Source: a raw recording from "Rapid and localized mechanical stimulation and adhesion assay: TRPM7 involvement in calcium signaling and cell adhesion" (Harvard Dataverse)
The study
The authors briefly vibrate a soft gel beside cultured human umbilical vein endothelial cells (HUVECs) with a glass probe and record calcium. One series varies the gel coating; the other compares siRNA against the ion channel TRPM7 with non-targeting siRNA.

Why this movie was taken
It is one of many single-field recordings in the siRNA series, made so that cells could be compared between treatments; it was not chosen as an example. Cells received TRPM7 siRNA 2 days earlier and sit on fibronectin-coated 20 kPa polyacrylamide at 37 °C. Left: DIC. Right: same field, YPet/ECFP ratio of the Cameleon calcium sensor (higher = more calcium; blue <=1.5, cyan 2.0, green 2.7, yellow 3.7, red >=5). Brightness follows sensor fluorescence; colour in dim areas is unreliable. Widefield, 40x; pixel about 0.4 µm (inferred). 30 unevenly spaced frames over 543 s: every 30 s to 120 s, a pause, then 229 s onward at about 5-10 s, and 30 s from 423 s. The stimulus (about 207 Hz, probe about 6 µm from the cell edge) falls in the pause between frames 5 and 6; it is not filmed and the probe position is not logged. Images are smoothed and background-subtracted, without bleach or drift correction.

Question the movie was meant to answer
Does the calcium ratio in these TRPM7 siRNA-treated cells differ before and after the vibration, and if so when and where?

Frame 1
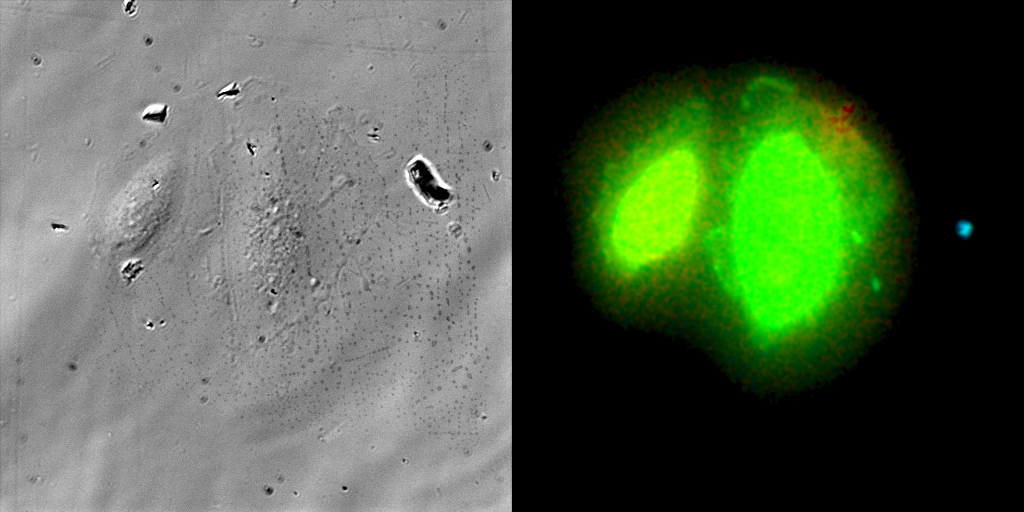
Two neighbouring HUVECs, endothelial cells from the umbilical vein, are spread on a soft fibronectin-coated gel, which they normally grip through integrin adhesions coupled to actin. At rest, endothelial cells keep cytosolic calcium low by pumping it out across the plasma membrane and into the ER. A mechanical pull can open calcium-permeable channels, and release from the ER can amplify that entry; in HUVECs vibrated on gels, removing outside calcium or blocking stretch-activated channels weakens the response, and emptying the ER keeps it local [PMC3203865]. TRPM7 is one candidate channel; siRNA should have reduced it here, though this movie cannot show by how much. Cameleon reports the balance: calcium-bound calmodulin folds onto its partner peptide, bringing ECFP and YPet closer and raising the ratio. The vibration will strain the gel, and probably the adhesions, to test whether calcium still rises with less TRPM7.

Before stimulation, both cells look quiet, with a nearly uniform ratio across each cell body: about 2.9 in the larger cell and 3.2 in its smaller, more compact neighbour. Other cells recorded for this series mostly rest at about 1.7–2.4, so these two may start with raised calcium; but the ratio is uncalibrated and each cell is best compared with itself. The sensor is brightest over the thick, granular cell centres and faint in the thin margins, so the apparent high-ratio patch at the larger cell's edge is not trustworthy evidence of local calcium entry. One frame cannot establish a stable baseline.

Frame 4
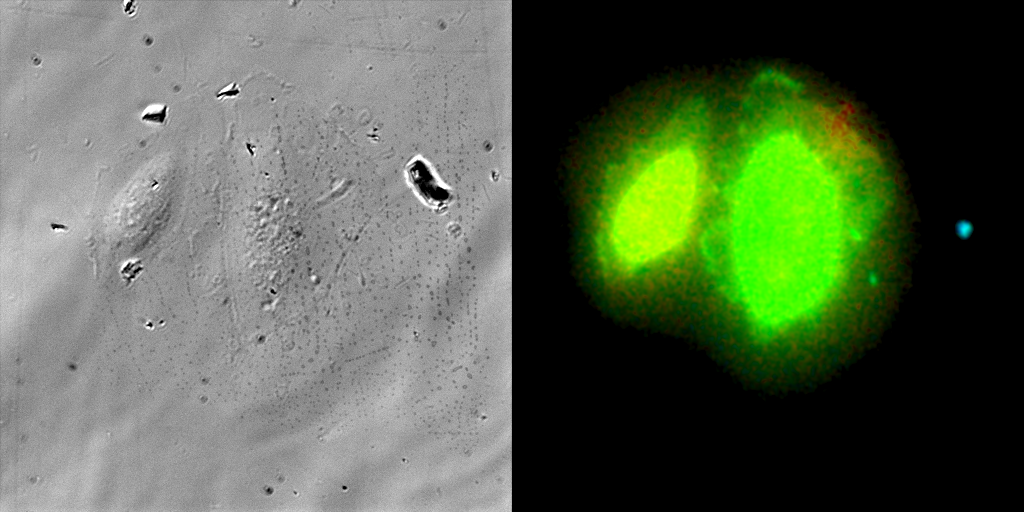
Neither cell is at a true steady state, although neither fires a calcium event: no spike, oscillation or spreading wave crosses either cell body. By the recording schedule, this fourth pre-stimulus frame falls about 90 s in, later than its label. The ratio climbs smoothly and almost in parallel, from about 2.9 to 3.0 in the larger cell and from 3.2 to 3.3 in the smaller one. Influx may slightly exceed pumping in both, or uneven bleaching or a pH change could mimic it. A fluorescent particle beside the cells keeps a constant ratio, and two other TRPM7 siRNA cells from the same dish stayed flat before stimulation, so the creep is neither a drift in the detectors nor common to every recording. Later comparisons must allow for it.

The larger cell is also already pulling in its tapered lower end, by roughly 1.5–2 µm. Its margins are active: it reshapes its folds at the edge and on the flank facing its neighbour, where a narrow fold opens into a rounder loop. These are probably membrane ruffles driven by actin turnover. The high-ratio patch at the larger cell's edge persists before any vibration, so it cannot be a response to it.

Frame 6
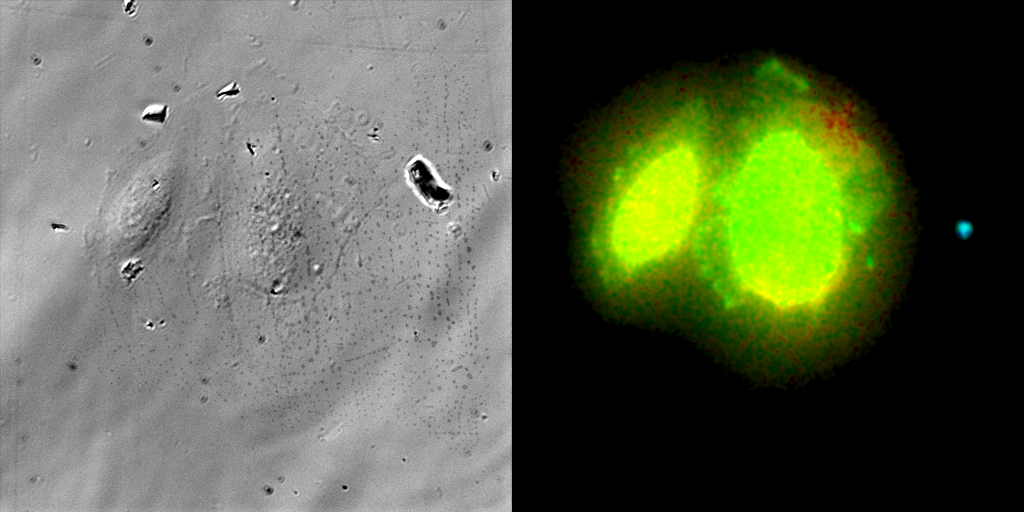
The larger cell has begun a local calcium rise at its lower end in this first frame after the vibration. By the schedule it falls near 229 s, after an unfilmed gap of about 109 s. A band along that end stands near 3.5, up from about 3.0 in the last frame before the gap. Its upper body reads about 3.2 and the smaller cell about 3.45, close to what the steady pre-vibration creep would have reached by now, so neither shows a clear response. Entry through strained channels at that end would fit, with or without local ER release; in other gel-vibrated HUVECs, including several in this dataset, calcium also rises first at one end. Movement or thickness could distort the thin rim. A higher local peak may have been missed.

The larger cell's tapered lower end has meanwhile shortened by about 7 µm and rounded, much more than its earlier slow retraction predicts (about 2 µm), and its granular contents end closer to the cell centre. Folds at its lower margin are gone, and a straight, club-ended fold on its outer flank has broken up. Calcium can activate myosin through calmodulin and myosin light chain kinase, so a contraction is plausible, though strained or lost adhesions could also let that end recoil.

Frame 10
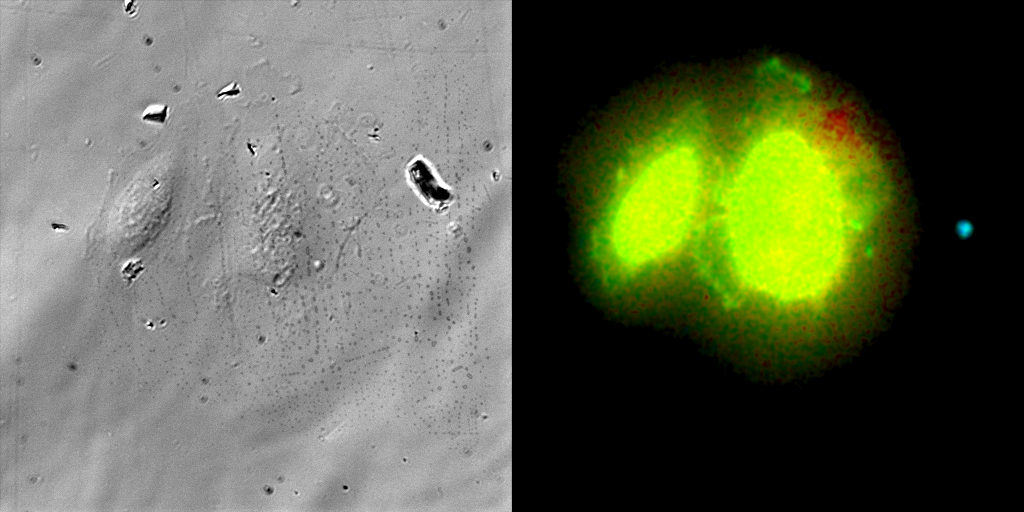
The larger cell's calcium rise is spreading from its lower end through the rest of the body. The rim stays near 3.5 for about 5 s, then eases, while the ratio climbs first in the lower third, then farther up, until the body is nearly even at about 3.4. This is several times faster than the earlier creep, and its progression makes an edge artefact an unlikely explanation for the rim. By the recording schedule it takes about 30 s to cross some tens of micrometres, slow for a regenerative calcium wave. Buffered diffusion of calcium from that end would fit; weak ER release could contribute, since far-reaching responses in vibrated HUVECs usually need ER stores and phospholipase C [PMC3203865].

The smaller cell does the opposite, dipping very slightly from about 3.46 to 3.42, so shared drift cannot explain both. It remains above every pre-vibration value. Its earlier value was on the line of its own creep, so the dip need not be recovery from a response.

The larger cell's lower end draws in by another 2–2.5 µm, consistent with continuing contraction or recoil. On its outer flank the disrupted fold reforms as a ring roughly 7 µm across, probably an actin-driven ruffle closing on itself. Calcium can evidently still change after TRPM7 siRNA, but the source and remaining TRPM7 are unknown.

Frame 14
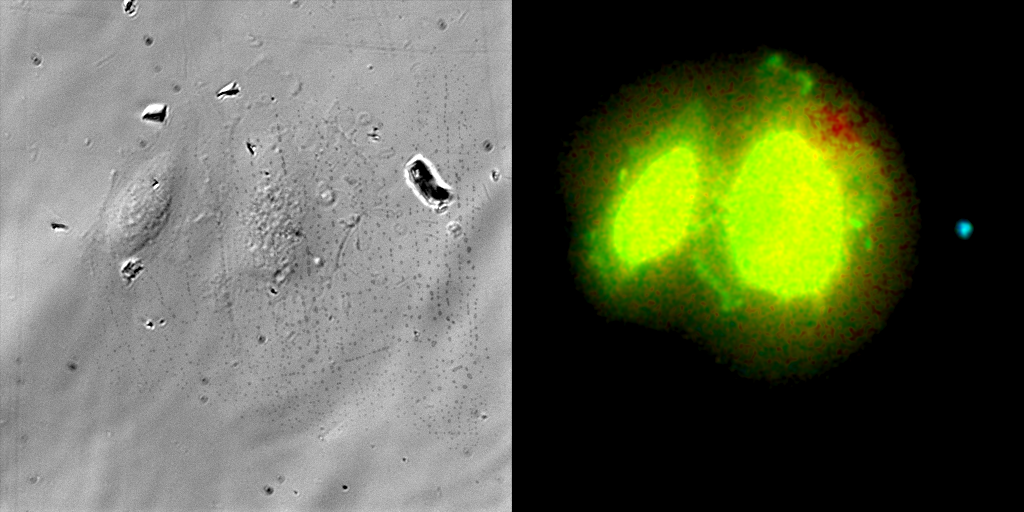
The larger cell now levels off with its calcium raised instead of building a new spike or wave. Its ratio settles at about 3.45, and the remaining difference between its lower end and upper body largely fades into patchy frame-to-frame variation. Calcium entry or ER release is probably almost matched by pumping, while diffusion evens out the cytosol. By the recording schedule, only tens of seconds pass here, so slow clearance cannot be excluded.

The smaller cell does not return to its starting level: after its slight dip it edges up again, from about 3.42 to 3.44, so the two cells now read almost the same. They differ mainly in how they got there, and nothing suggests that calcium is passing between them.

The larger cell's lower border draws in by about 1 µm more, without a fresh calcium rise. Sustained myosin tension or slow recoil after weakened adhesion could explain this. A fold at its upper edge curls into a hook, and the ring on its outer flank persists, so ruffling carries on while calcium is nearly level.

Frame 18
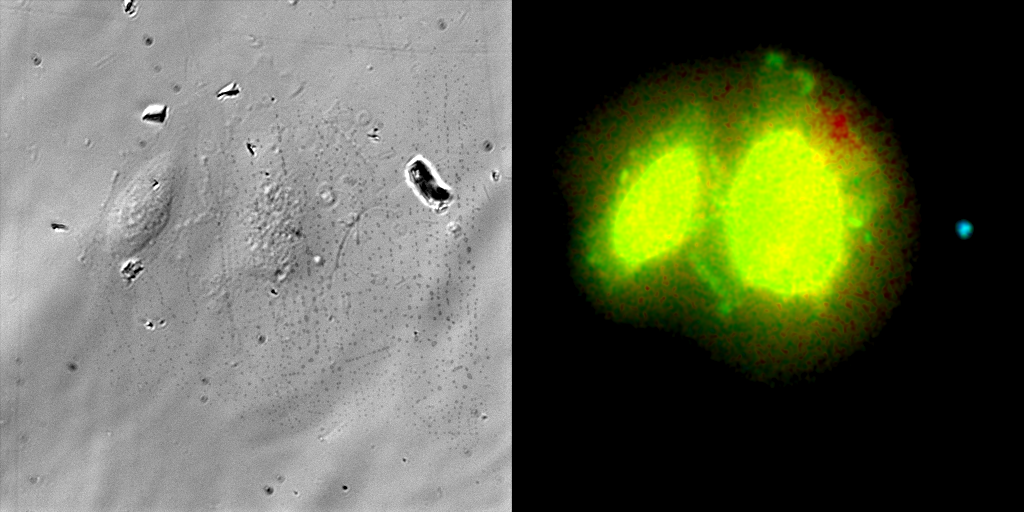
The larger cell holds its raised calcium near 3.45–3.5, with no new spike, oscillation or travelling wave. By the recording schedule about 40 s pass here, so entry or ER release probably still nearly matches pumping. Its upper and lower halves read the same to within about half a percent. A small area just inside the lower border is about 1 percent higher, but a similar patch was there before vibration, so it probably reflects local cell structure or thickness rather than a continuing calcium source.

The smaller cell creeps up alongside it, from about 3.44 to 3.47, without a sudden delayed response. Because both rise together so slowly, this part could again be a slow shared change in calcium or an effect of uneven bleaching.

The larger cell's lower end has nearly stopped drawing in, moving only about 0.4 µm, so contraction and adhesion may have come close to balance even though calcium remains up. Its membrane folds along the upper edge still reshape slightly, as they did before vibration, so this is probably ordinary actin-driven ruffling.

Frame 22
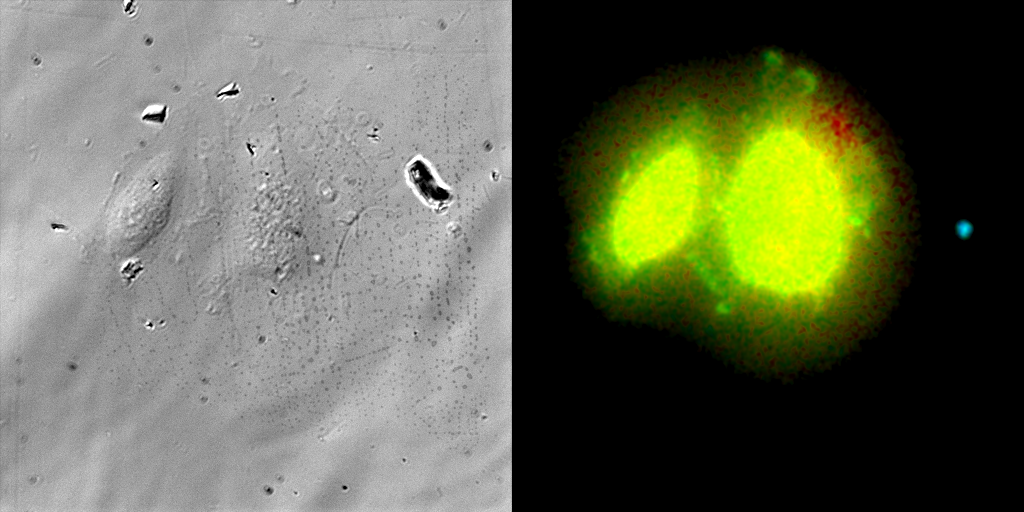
The larger cell is still holding its raised calcium, with its body near 3.5 and no new spike or wave. By the recording schedule about 40 s pass here, so supply and removal probably remain close to balance. The smaller cell also reaches about 3.5 by the same slow creep, so the two cells no longer differ in level, and it has not recovered to its starting ratio.

The plasma membrane is more active than the calcium signal. At the tip of the fold between the cells, a narrow end rounds into a knob about 5 µm across, with a lobed, partly ring-like relief in DIC. The sensor is brightest at its centre, so it is filled with cytoplasm, probably an actin-driven ruffle bunching up; no sensor-free lumen shows that it is taking up fluid. Similar folding occurred before vibration, so this need not be a response. The ring on the larger cell's outer flank also persists. The larger cell's lower end draws in by barely half a micrometre, so the raised calcium is accompanied by very little further retraction.

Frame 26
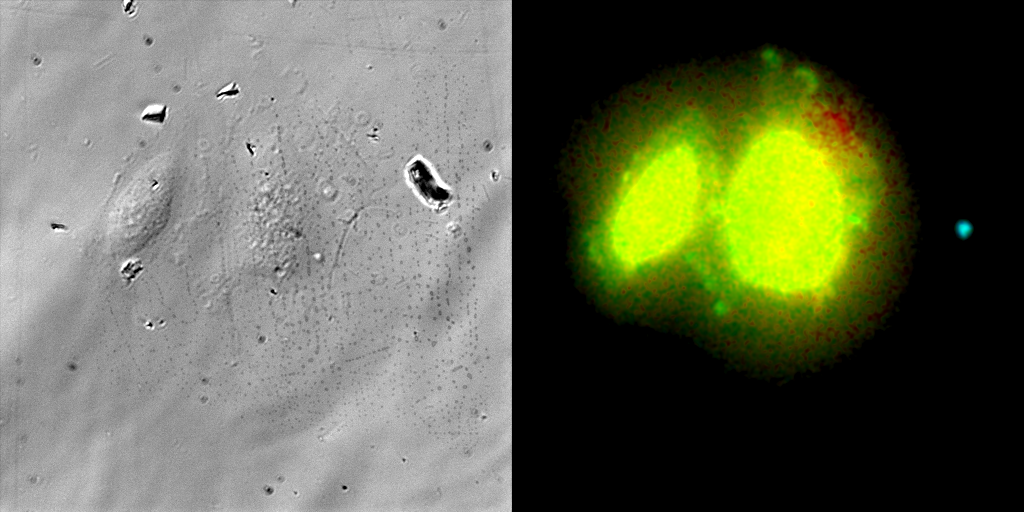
The larger cell still holds its calcium plateau, with its body at about 3.5 and only shifting flicker. By the recording schedule this frame falls near 423 s, about 190 s after the first post-vibration frame. Another TRPM7 siRNA cell from this dish took several minutes to lose most of its rise, so slow clearance alone might keep calcium up for part of this time; the absence of any decline favours continuing entry, a leak or a shifted pump balance, though uneven bleaching or the earlier creep could also support the level. The smaller cell tops out at 3.5 and begins to ease, still above its pre-vibration ratio.

At the tip of the fold between the cells, the knob stays filled with cytoplasm, brightens and compacts, then starts to fade over about 40 s. Its lobed relief meanwhile smooths towards a single ridge. This looks like a ruffle bunching and then relaxing as its actin turns over; a sealed macropinosome large enough to resolve should show a dark lumen, and none appears. Calcium in the cell bodies does not change with it.

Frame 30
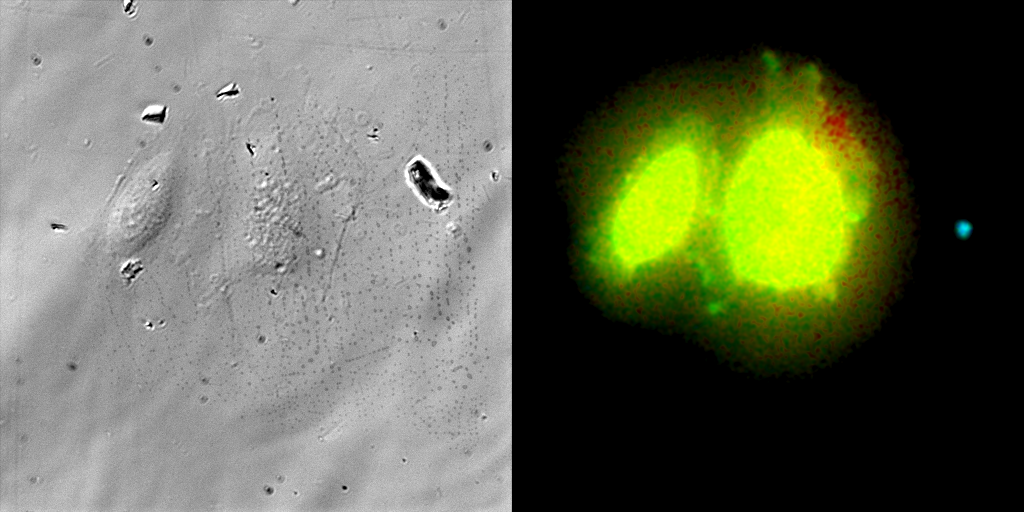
The larger cell ends the recording with its calcium still raised. Its body stays near 3.5 for another two minutes by the schedule and dips only slightly in the last frame, against 2.9 at the start, so the plateau lasts over five minutes after the first post-vibration frame. The smaller cell eases from about 3.5 to 3.44, but ends well above its starting 3.2. Extending the larger cell's pre-vibration creep would reach about the same final level, so its lasting elevation cannot safely be credited to the vibration; the fast rise that began at its lower end can be separated from that creep. Continuing entry or altered pumping remains possible.

Shape keeps changing on this plateau. The larger cell's lower border flattens and draws in by about 1 µm, and a corner sharpens, perhaps because tension is pulling between remaining adhesions. At the upper edge a curled fold collapses into a narrow one, and the long-lived ring on the outer flank opens into an elongated fold. The knob between the cells stretches into a short ridge.

The ratio therefore differs before and after vibration in both cells, but only the larger one shows a rapid local response. Without a control siRNA cell here, or the vibration itself on film, this cannot define TRPM7's role.

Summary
HUVECs grip their gel through integrin adhesions and keep cytosolic calcium low by pumping it out or into the ER. Strain can open calcium channels, and ER release can add to the entry. Cameleon reports the balance as a ratio.

Before stimulation (0 to 120 s), neither cell spiked, but both crept steadily upward, from 2.9 to 3.0 in the larger cell and 3.2 to 3.3 in the smaller, while margins ruffled and the larger cell's lower end slowly drew in. In the first frame after the unfilmed vibration (about 229 s by the schedule, labelled 94 s), the larger cell's lower end had jumped to about 3.5, while its upper body and the smaller cell stayed near the line of their earlier creep. That lower end had shortened by about 7 µm and rounded, probably by contraction or recoil from weakened adhesions. Over the next 30–45 s the rise spread through the body, which evened out at about 3.45 and then stayed near 3.5 until 543 s. The smaller cell dipped slightly to 3.42, crept to 3.5 by about 400 s and ended at 3.44; it never returned to its starting level. Retraction slowed strongly by about 340 s (labelled 318 s), while ruffling continued.

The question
Partly. The ratio is higher in every post-vibration frame than before, in both cells. Only the larger cell shows a change that drift cannot mimic: a rapid rise that starts at its lower end (labelled 94 s) and fills the body by about 263–273 s (first labelled 169 s). The smaller cell shows no clear response beyond its earlier creep. The long plateau is less certain evidence, because extending the pre-vibration creep would reach a similar level by the end. Onset falls in the unfilmed gap, so the vibration is a likely cause but not a proven one. With no non-targeting siRNA cell in this field and no measured knockdown, the movie cannot show what TRPM7 contributes.

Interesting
1. The larger cell's lower end retracts where its ratio is first highest. Calcium may activate myosin there, or adhesion loss may open channels; in vibrated HUVECs, blocking myosin light chain kinase also reduces cell-wide calcium responses [PMC3203865], so tension may act upstream. Slow retraction had begun before vibration, and the order inside the gap is unknown. Filming through the vibration with an adhesion marker, with and without a myosin inhibitor, would test this.

2. The rise starts locally and becomes cell-wide within about 45 s. Calcium entering at one end and diffusing would fit, but ER release usually supports such spread [PMC3203865]. Removing external calcium or emptying the ER beforehand would separate these. The smaller cell's lack of a clear response could reflect distance from the probe, adhesion or remaining TRPM7; logging the probe and staining TRPM7 afterwards would help.

3. Ruffles remodel before and after vibration without matching cell-body calcium changes. One fold tip becomes a cytoplasm-filled knob, and an outer-flank fold breaks up across the vibration, reforms as a ring for over three minutes, then opens again. Ruffling may run independently of bulk calcium; local signals could be missed. A membrane-targeted calcium sensor with an actin marker would test that, and fluorescent dextran would test for macropinocytosis, which nothing here demonstrates.

